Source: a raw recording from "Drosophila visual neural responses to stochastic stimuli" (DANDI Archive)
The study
The authors alter ion channel expression in single cell types of the fly motion-detection circuit and image direction-selective T4 (light edges) and T5 (dark edges) cells, to ask how input timing sets speed tuning. T4 receives excitation from Mi1 and Tm3 and inhibition from Mi4 and CT1.

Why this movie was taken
It is one recording of many across manipulations and genetic controls, not chosen for what it shows. Living female Drosophila, optic lobe, two-photon imaging (930 nm); RNAi against the calcium channel cacophony in Mi4. T4 and T5 carry GCaMP6f, brighter when calcium rises. Left: fluorescence, fixed contrast. Right: dF/F against each pixel's 25th percentile in the clip, -88.7% (black) to +343.7% (white), so no change is dark grey. The clip is 0 to 59.69 s, 195 frames, each averaging 4 raw frames (13 Hz assumed; the series header says 3 Hz), from the first 780 of 12762. Visual stimuli were used in the session, but what was shown during the clip is not stored. Frames appear already motion-corrected; black margins and jumps can remain (90 raw frames were moved back). Horizontal stripes or uniform flicker are probably stray stimulus light. Scale not recorded.

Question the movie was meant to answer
How do T4 and T5 calcium signals behave during visual stimulation when cacophony is targeted in Mi4, and where and when in the field do they change, if at all?

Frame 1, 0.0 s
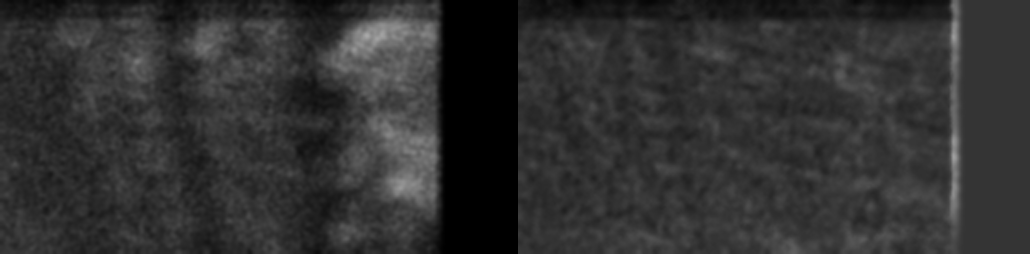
T4 and T5 are the fly's first direction-selective neurons. T4 dendrites in the medulla detect moving light edges and T5 dendrites in the lobula detect moving dark edges, and both send axons to the lobula plate, where four layers each carry one direction. T4 compares inputs from neighbouring points in space that arrive with different timing: Mi1 and Tm3 excite it, while Mi4 and CT1 inhibit it. When the inputs align, T4 depolarises, calcium enters and GCaMP6f brightens.

Cacophony is the calcium channel that drives transmitter release at many fly synapses, so its RNAi in Mi4 probably weakens or retimes Mi4's GABAergic inhibition of T4. Knockdown strength cannot be judged here, and T5, which lacks direct Mi4 input in known wiring, should be less affected.

At this moment the T4/T5 processes are near their resting calcium: dF/F is low and almost even, with only faint mottling that shot noise could explain. Resting GCaMP6f is strongest in a lobed region separated by a dark gap from dimmer tissue with a few brighter patches. These differences may reflect how densely labelled processes are packed, rather than activity; which neuropil each belongs to is uncertain. The thin bright rim at the margin is a motion-correction edge, not a response.

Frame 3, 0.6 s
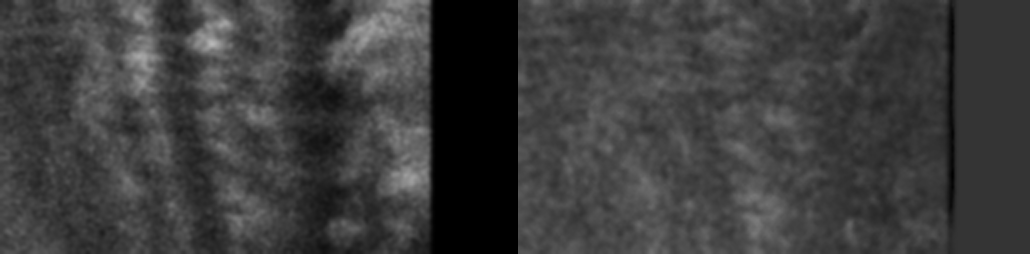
The dimmer tissue now resolves into four roughly parallel bands of T4/T5 processes: an outer one, a brighter strip, then, across a dark gap, an inner one and a fourth facing the lobed region. T4 and T5 terminals are known to fill four lobula plate layers, one per cardinal direction (PMC7069908), so the bands are probably those layers. T4 cell bodies lie in the cortex beside the lobula plate and send fibres through all its strata (PMC6797552), so the lobed region is perhaps a group of somata. Both identities are guesses.

dF/F rises modestly in patches: two appear by 0.3 s, one in the outer and one in the inner band; the outer one then fades while the inner one persists at lower contrast, and a small spot joins near the fourth band by 0.6 s. The lobed region stays nearly flat.

Local calcium entry could produce this, since GCaMP6f can rise within a few hundred milliseconds. But the bands sharpened as the field shifted, and even the dimmest tissue is lifted, so refocusing or stray light could explain much of it. The low dF/F at 0.0 s may partly reflect displaced tissue. Nothing yet separates T4 from T5 or reveals an effect of weakened Mi4 output.

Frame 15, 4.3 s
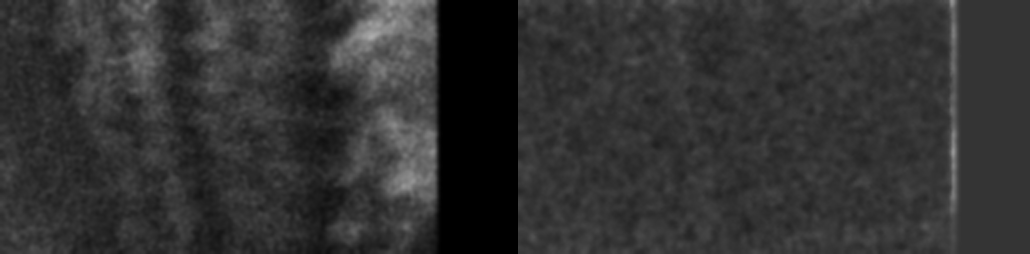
The banded T4/T5 processes return to low calcium and stay there. The modest dF/F rise at 0.6 s has shrunk to a couple of weak spots by 1.2 s and is gone by 1.8 s, and no comparable patch appears through 4.3 s. A fall over about a second fits calcium being pumped out of terminals after a brief entry, with GCaMP6f releasing its calcium over several hundred milliseconds.

This favours activity more than my last note did: at 3.1 and 3.7 s the field shifts back to roughly its 0.6 s alignment, yet the patches do not return, and the lobed region keeps its form throughout. Drift in depth remains possible. The thin outlines flickering along the lobed region's border at 1.2 and 3.7 s are probably residual motion.

The quiet stretch shows no sustained calcium elevation despite the Mi4 manipulation, but without stimulus timing it cannot tell absent drive from weak responses.

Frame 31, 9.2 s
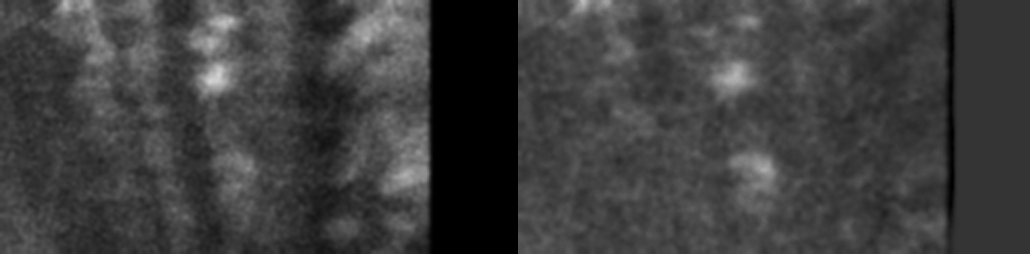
T4 and T5 processes now show clear calcium entry after about three more seconds of rest. Apart from a faint arc in the outer band at 7.7 s, dF/F stays flat; from 8.0 s GCaMP6f climbs in that band near the field edge and in a clump of the inner band, both strongly raised (dF/F above 1) by 8.3 s. The fourth band, nearest the lobed region, rises weakly with them, while the strip barely changes. The field is still closely aligned with the quiet frames at 8.3 s, so motion does not readily explain this.

By 9.2 s those first sites are dimming, while a new patch has brightened farther along the inner band. Lobula plate terminals are known to be retinotopic, so if these bands are layers, the handover suggests that drive moved to another part of visual space, as a moving edge could do. Local, brief responses fit individual columns being excited in turn.

The lobed region barely responds. The weak, broad lift at 9.2 s may be stray light or the accompanying shift. T4, T5 or both can evidently still respond, but an effect of Mi4 knockdown cannot be isolated without controls.

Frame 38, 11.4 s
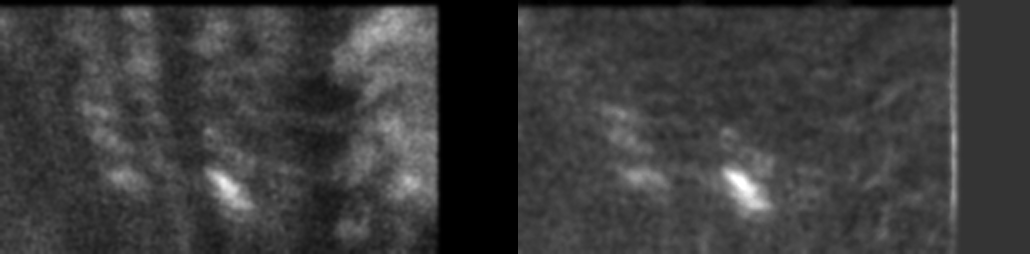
T4/T5 calcium entry moves along both bands in the same direction. In the inner band, the clump active at 9.2 s declines through 9.8 s and is near baseline by 10.5 s. The patch farther along fades more slowly, to a weak glow by 10.8 s, before a compact, oblique site beside or partly within it lights within about 0.3 s and is brighter still at 11.4 s. The outer band follows a similar course: its midportion becomes active around 9.8 s, then a site farther along joins by 11.4 s.

This strengthens the retinotopic reading, since a feature crossing visual space would probably excite successive columns. The field shift is too small to explain these new sites, and the lobed region stays nearly flat.

If the bands are layers with different preferred directions, their joint activity could reflect oblique or mixed motion, broad tuning, or reduced inhibition after Mi4 knockdown. Without the stimulus and controls, these cannot be separated.

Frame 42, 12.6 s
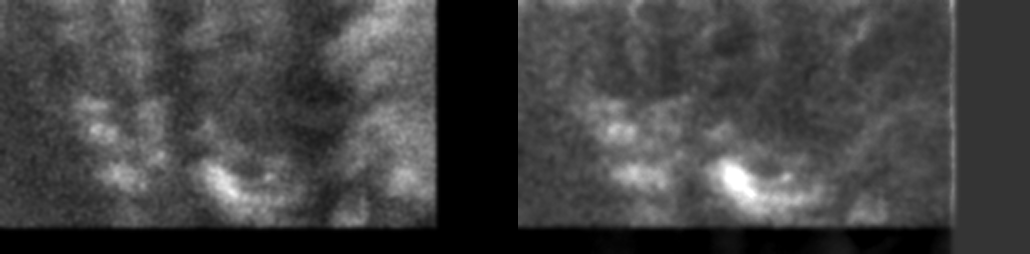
T4/T5 calcium now spreads to further bands beside the sites lit at 11.4 s. The oblique inner-band site strengthens by 11.7 s and stays high through 12.6 s. From 12.0 s GCaMP6f also rises beyond its far end, and by 12.6 s it forms a curved stretch reaching toward the lobed region, with one small hotspot. This stretch lies in the fourth band at the same level, so terminals of another layer are probably recruited by drive to the same part of visual space, although axon branches could contribute.

The outer band dims around 12.3 s, then both its sites brighten by 12.6 s. The strip between it and the inner band also rises weakly, most at its deep end, level with the active outer and inner sites. All four bands are thus active at one level. Renewed activity at the earlier outer site complicates my one-way progression at 11.4 s: repeated edges, wider motion or several directions may fit better than a single sweep.

Motion correction shifted these frames more, so depth movement could contribute to the weaker gains, as could stray light to the broad lift at 12.6 s. Persistent calcium is compatible with reduced Mi4 inhibition, but equally with prolonged stimulation.

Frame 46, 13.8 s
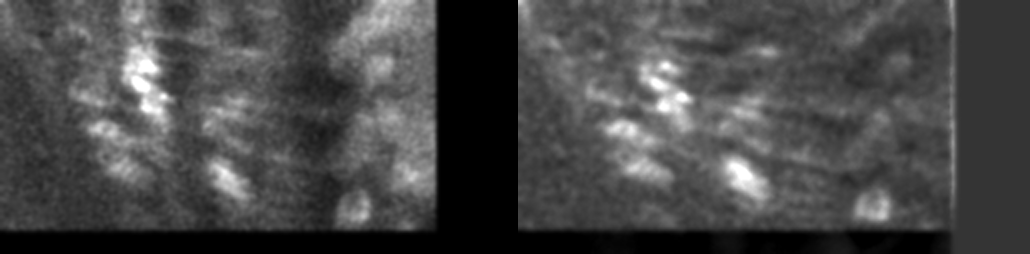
T4/T5 calcium entry now passes along the strip, the band between the outer and inner ones, toward the field edge. This is opposite to the earlier progression of the outer and inner bands. The strip's deep end peaks near 12.9 s at a modest level; nearer the edge several compact puncta flare by 13.5 s, and by 13.8 s more have joined farther along, away from the oblique inner-band site. Puncta of this kind are probably individual terminals or boutons. If the bands are layers, the strip may prefer another direction and answer motion returning across the same columns. Broader tuning after Mi4 knockdown would not by itself explain the reversed order.

The oblique inner-band site and both outer sites stay active, although the inner one shrinks somewhat. The curved stretch in the fourth band is still raised at 12.9 s and roughly halves by 13.5 s, slow enough for GCaMP6f to follow, so it was probably a real response.

Thin parallel streaks toward the lobed region, clearest at 13.8 s, could be axons or cell-body fibres, which in T4 cross every lobula plate stratum (PMC6797552). But fine structure sharpens field-wide, so a focus shift is equally plausible, as it is for the rounded profile brightening near the lobed region.

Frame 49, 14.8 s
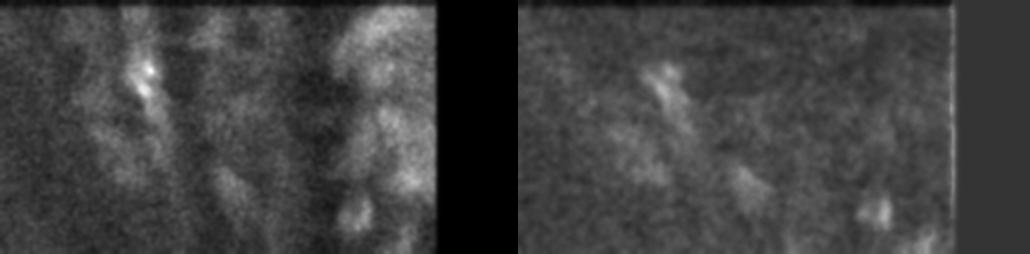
T4/T5 calcium now falls in every active band, probably because excitatory drive has ended or moved on and terminals are clearing calcium. The oblique inner-band site loses much of its signal by 14.2 s and is a weak glow by 14.8 s, while the weaker inner-band patch fades too. The outer sites also decline, although one end of that band brightens briefly at 14.2 s. The strip, recruited last, keeps bright puncta through 14.5 s; its deep end has been falling since about 13 s, while the stretch nearer the field edge holds longest, as expected if drive travelled that way. A decline over about a second fits GCaMP6f, but the abrupt loss of puncta at 14.8 s coincides with blur and a field shift, so motion probably exaggerates it.

The parallel streaks fade at 14.2 s and partly return at 14.5 s as fine structure resharpens, favouring focus over calcium in fibres. The rounded profile outlasts the terminals, so it probably reflects displaced tissue.

This recovery argues against indefinitely sustained activity after Mi4 knockdown, but cannot show whether responses are prolonged.

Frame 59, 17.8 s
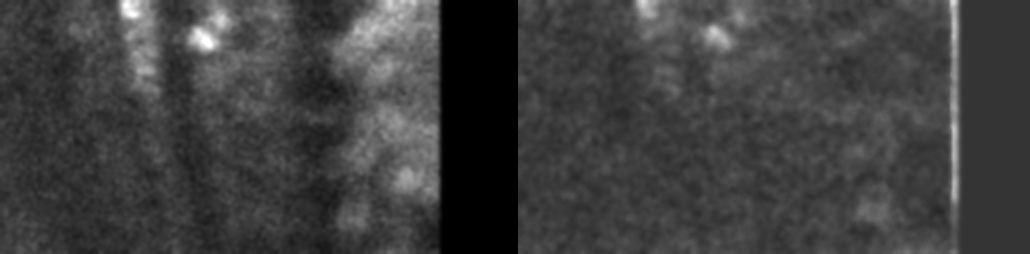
T4/T5 terminals finish clearing the last calcium response, and the strip starts a new one almost at once. The stretch still bright at 14.8 s drops sharply by 15.4 s. The diffuse outer patch and the oblique inner-band site fade more gradually, and by 16.3 s only weak traces remain, consistent with calcium extrusion and GCaMP6f unbinding once drive stops. The ripples at 15.4 and 15.7 s reflect residual motion.

The strip's midportion leads the new response: it creeps up from 16.3 s and reaches a dF/F near 0.5 by 16.9 s, while the inner band is still close to baseline. From 17.2 s the strip lights near the field edge and a compact inner-band clump joins; both approach 1 by 17.8 s, as the midportion slips back. Drive therefore passes along the strip toward the edge, the direction it took before 14 s. The far ends of the bands stay quiet, so if they are retinotopic, drive has returned to another part of visual space. A second stimulus sweep is plausible, with spontaneous activity less likely for ordered, paired sites.

The return to near-baseline shows that Mi4 knockdown does not abolish recovery here; whether it alters response duration remains untestable.

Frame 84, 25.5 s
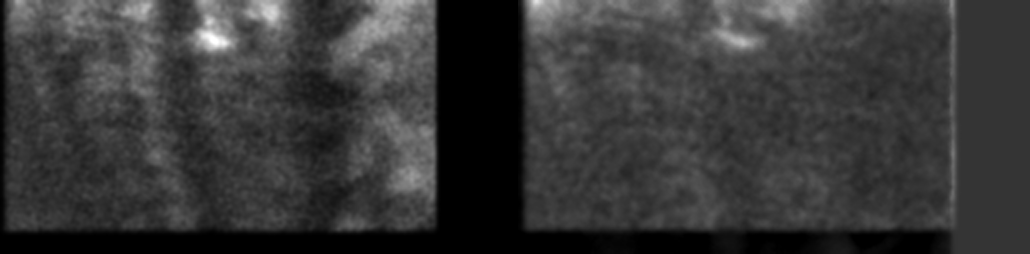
T4/T5 terminals complete one calcium response, rest briefly, then respond near the field edge in two pulses. The compact inner-band clump stays intense through 19.7 s, falls by more than half by 20.3 s and is near baseline by 21.5 s. A site in the fourth band, beside it, is active over the same period. In the strip, the edge activity peaks near 17.8 s and decays, and the midportion lit at 16.9 s brightens again at 20.0 s, so drive may have come back across the same columns.

From 21.8 s the strip's edge and the inner band rise together; the strip peaks at 22.5 s while the inner band holds an elongated profile slightly beyond the old clump. Outer-band terminals at the opposite end of the field brighten in the same pulse, peak at 22.5 s and are quiet by 23.7 s, so a single local edge is an insufficient explanation. The second pulse peaks at 24.6 s in both strip edge and inner band, and the fourth band joins at the edge by 25.2 s. The changed inner shape probably means partly different terminals, though a depth shift could contribute.

The field shift at 25.5 s makes extra brightness in the other bands near the edge uncertain. Repeated recovery again shows that Mi4 knockdown does not lock terminals in a high-calcium state.

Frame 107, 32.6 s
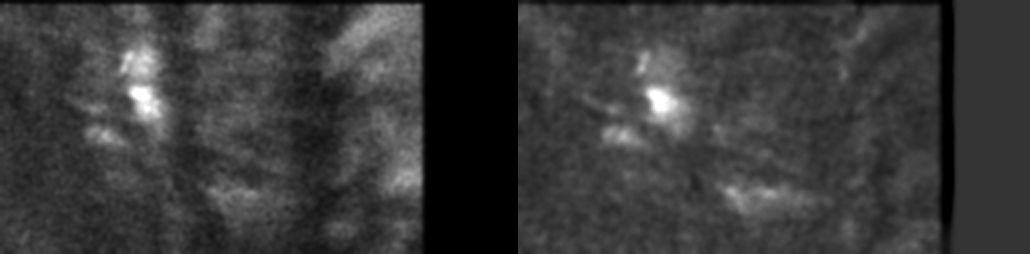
T4/T5 terminals hand the last response along the outer band, rest for over three seconds, then admit calcium strongly at new sites. The edge sites fade by 26.8 s. Meanwhile a compact outer-band patch rises at 26.2 s, peaks at 26.5 s and gives way by 26.8–27.1 s to terminals farther from the edge, with weaker gains at similar levels in the strip and inner band. This fits drive passing to other columns, although fine structure sharpens at 26.5 s, so focus and stray light may add to the weaker gains. Only faint traces remain at 28.0 and 28.9 s, and dF/F is nearly flat from 29.2 to 31.7 s.

The strip stirs faintly at 32.0 s. By 32.3 s a clump of it is bright, and a nearby outer-band site and an elongated patch deep in the inner band, extending into the fourth, have joined within the same 0.3 s; all peak at 32.6 s, the strip highest. The field shifts again, but these gains are too strong and local for motion alone; the lobed region's outlines are probably motion. Recruitment across several bands again suggests a wide or multi-feature stimulus, or broad tuning. The quiet baseline shows that reduced Mi4 output, if achieved, does not leave T4 continuously active.

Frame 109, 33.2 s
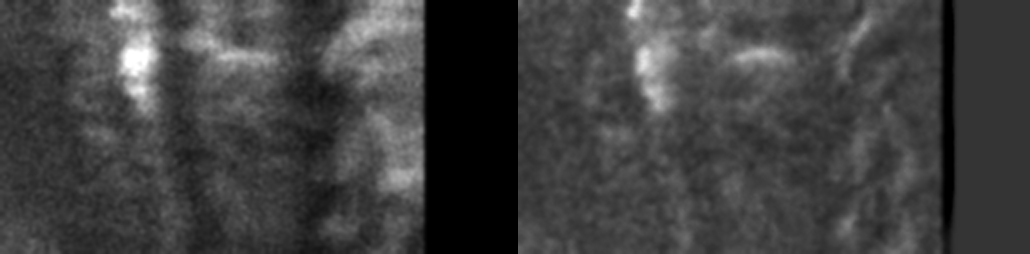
T4/T5 calcium entry passes along the strip, toward the field edge, within about 0.6 s. The clump strongest at 32.6 s falls by about a third by 32.9 s as its neighbour flares. By 33.2 s the first clump has lost more than half of its dF/F, the neighbour is still high and a third site brightens at the edge, although a shifting correction margin there makes its onset less certain. Staggered peaks like these fit neighbouring terminals being driven in turn.

The inner band changes too. Its elongated patch drops by almost half by 32.9 s and to about a third by 33.2 s, while a thin profile near the same edge, crossing the inner and fourth bands, lights up. The distance between patch and profile looks too wide for one local edge, so a separate feature is more likely. Losses this quick are near GCaMP6f's limit, so focus may contribute.

The strip ran toward this edge at 13–14 s and again at 17 s, so it has now done so three times, while the outer and inner bands ran away from it by 11.4 s. Layers preferring opposite directions could explain that, but without the stimulus it is a guess, and whether Mi4 knockdown broadens direction tuning remains untestable.

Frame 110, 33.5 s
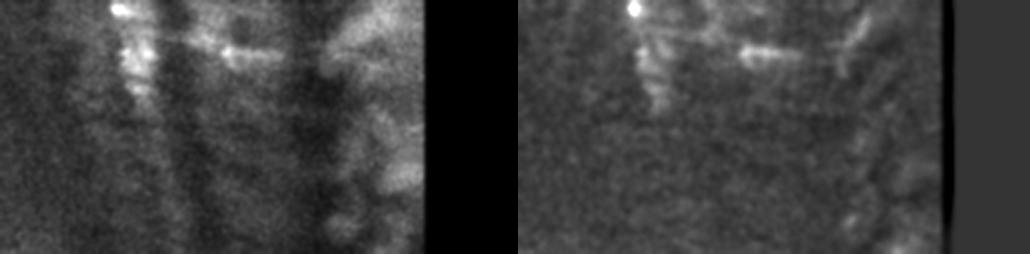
T4/T5 calcium entry finishes its handover along the strip toward the field edge. The edge site that appeared at 33.2 s is now intense, while the clump behind it dims and breaks into smaller spots. Its correction margin made that onset uncertain before; the stronger signal now favours real activity. Drive has probably moved on to the next terminals, leaving earlier ones to clear calcium while GCaMP6f releases it.

The thin inner-band profile also gains calcium, most at the end facing the strip, where a short side branch shows. It runs across the band rather than along it, so it could be an axon ending in a small arbor, since T4/T5 axons are known to enter the lobula plate across its layers. A fainter thread now spans the dark gap toward the strip, but motion within the averaged frames could draw such a line and segment the clump. Simultaneous rise and fall at neighbouring sites argues against uniform flicker; it says nothing specific about Mi4.

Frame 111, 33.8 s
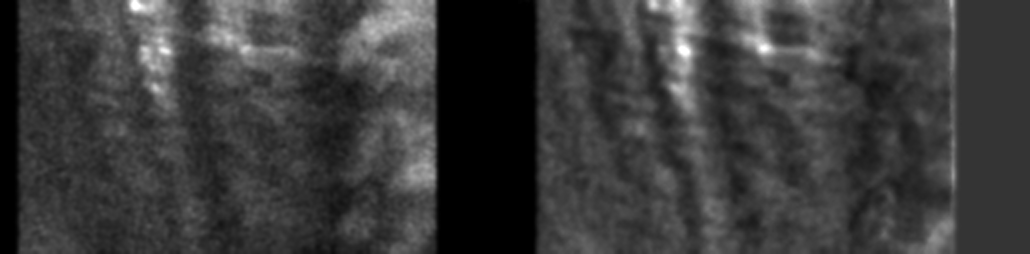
T4/T5 terminals in the strip and inner band begin to lose calcium, with no clear new recruitment. The whole field shifts by roughly the width of a small terminal clump, and dF/F now rises as stripes along every band, including quiet stretches. Because dF/F compares each pixel with its own baseline, labelled processes displaced onto normally dim pixels produce false gains. Once the displacement is allowed for, GCaMP6f is down by about a third in the strip clump and in the inner-band profile and by a fifth at the edge site, so the strip's apparent flare is motion rather than fresh calcium entry.

In raw fluorescence, the strip clump resolves into puncta, probably boutons in sharper focus, and the edge site stays bright although partly cropped. The thin inner-band profile looks dimmer and finer, with calcium signal concentrated at its strip-facing end. It is probably clearing calcium, though it may also be leaving focus.

Its side branch is no longer distinct, weakening my small-arbor reading, but the faint thread toward the strip travels with the tissue, making a real neurite more likely than I suggested. Nothing here bears on Mi4.

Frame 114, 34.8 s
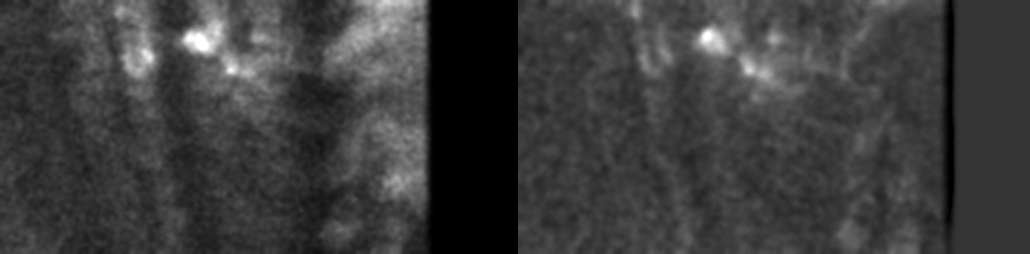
T4/T5 terminals in the strip lose a large part of their calcium signal while those on the inner band's strip-facing side take up more. Once the field shifts back at 34.2 s, the stripes along every band vanish, confirming that most of the 33.8 s flare was displacement. Allowing for residual shifts, the strip clump has fallen to about a third of its peak and hovers there with a slight rebound, and the edge site is also down to about a third by 34.8 s. The strip is therefore still clearing rather than empty.

The inner-band signal is dim and blurred at 34.2 s, when frames at two positions are averaged together. It grows at 34.5 s and is intense by 34.8 s, with a second site and a small spot deeper, toward the fourth band. These lie about where the thin profile's strip-facing end was, so they are probably the same terminals, or close neighbours, driven further. That fits local excitation rather than flicker, although refocusing after 34.2 s may steepen the rise.

The thin profile itself is no longer distinct, so its link to these terminals stays unproven, as does any Mi4 effect.

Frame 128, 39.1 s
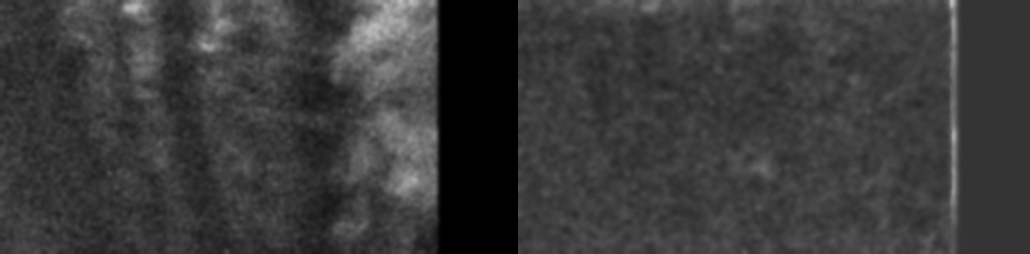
T4/T5 terminals pass their calcium response deeper along the inner and fourth bands, then all four bands fire together at the field edge before returning to rest. The inner-band site bright at 34.8 s halves by 35.7 s while puncta deeper in the band and beside it peak at about 35.1 s, so activity moves away from the edge. An outer-band patch at a similar level joins from 35.1 s. The inner and fourth-band sites weaken by 36.3 s, consistent with calcium clearance, but the outer patch holds until about 36.6 s.

At 36.9 s the strip brightens strongly near the edge, with the outer, inner and fourth bands beside it; strip and outer band peak at 37.2 s and the fourth at 37.5 s. This second wave fits drive reaching columns at or beyond the edge, as at 33.2 s, although shift and blur at 36.9 s confuse its onset.

By 38.5 s the edge signals are down by about half, and by 39.1 s dF/F is low everywhere except a faint patch deep in the inner band. The inner-band spot still visible in raw fluorescence is therefore probably densely labelled resting tissue. Recovery is again intact, but the lasting inner-band activity could reflect successive drive as easily as weakened Mi4 inhibition.

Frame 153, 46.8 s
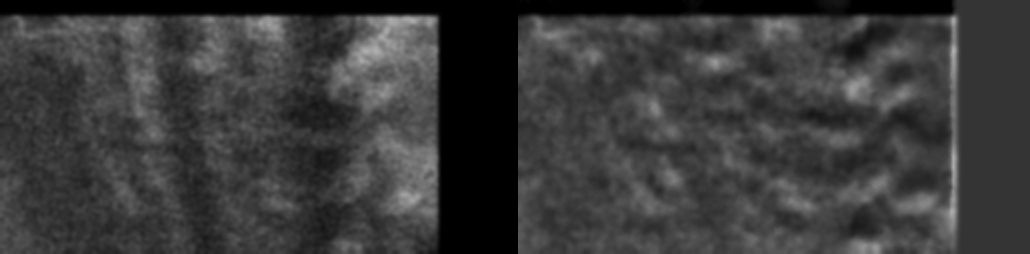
T4/T5 terminals make only weak, local responses for about five seconds, then enter a broader one that motion obscures. From 39.1 to 44.3 s most of the field stays near resting calcium, but a patch deep in the inner band lifts slightly until about 41 s, and at 42.2–42.8 s the outer band and the strip brighten together at one level (dF/F about 0.6 and 0.4), then fade by 43.4 s. The field is well aligned then, so this is probably a real, small response. Far outer-band terminals rise at 44.0–44.9 s.

At 45.5 s GCaMP6f rises diffusely across the outer band, the strip and the dark gap, most along the strip's midportion, where raw fluorescence also brightens. Its deep end is already raised at 45.2 s and a fourth-band site lights at the edge at 46.5 s, so drive may again be moving toward the edge, but the field is shifting and stray light could contribute. By 46.8 s the broad lift is gone; a few strip spots persist, which may be residual calcium.

The bright ridges paired with dark troughs, strongest in the usually unresponsive lobed region, indicate displaced tissue. The low baseline again shows no tonic T4 activation, but cannot measure Mi4's contribution.

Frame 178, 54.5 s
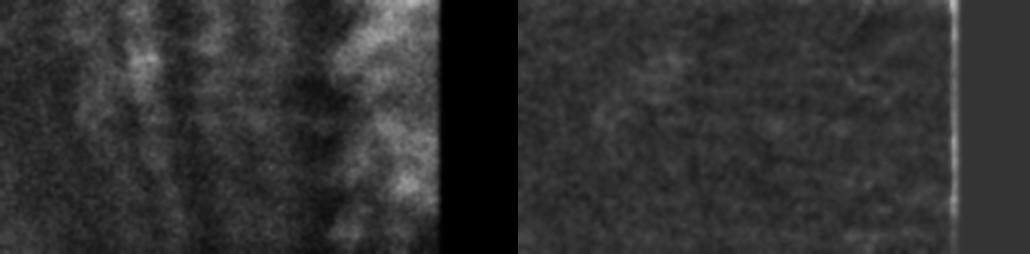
T4/T5 terminals make another brief local response and return to rest. At 48.0 s the displacement pattern persists at lower contrast, and the strip spots I called possible residual calcium at 46.8 s keep their places within it, so they were probably displacement too.

The tissue realigns at 48.3 s, and by 48.9–49.2 s GCaMP6f rises in the strip's midportion and, across the dark gap, in a compact site of the fourth band, nearest the lobed region; the inner band between them barely changes. Both sharpen by 50.5 s, with calcium farther along the strip, away from the field edge this time, while the lobed region stays flat. This fits paired local drive in two layers, although the strip's stacked spots may be partly motion.

A thin process beyond the outer band also shows from about 48.0 to 50.5 s. It could be an axon entering from the chiasm, or a focus change. The active sites drop together at 50.8 s and are near baseline by 52.0 s. A faint rise in the strip and outer band at 54.5 s is too weak to call a response. Clearance again works; Mi4's effect remains untestable.

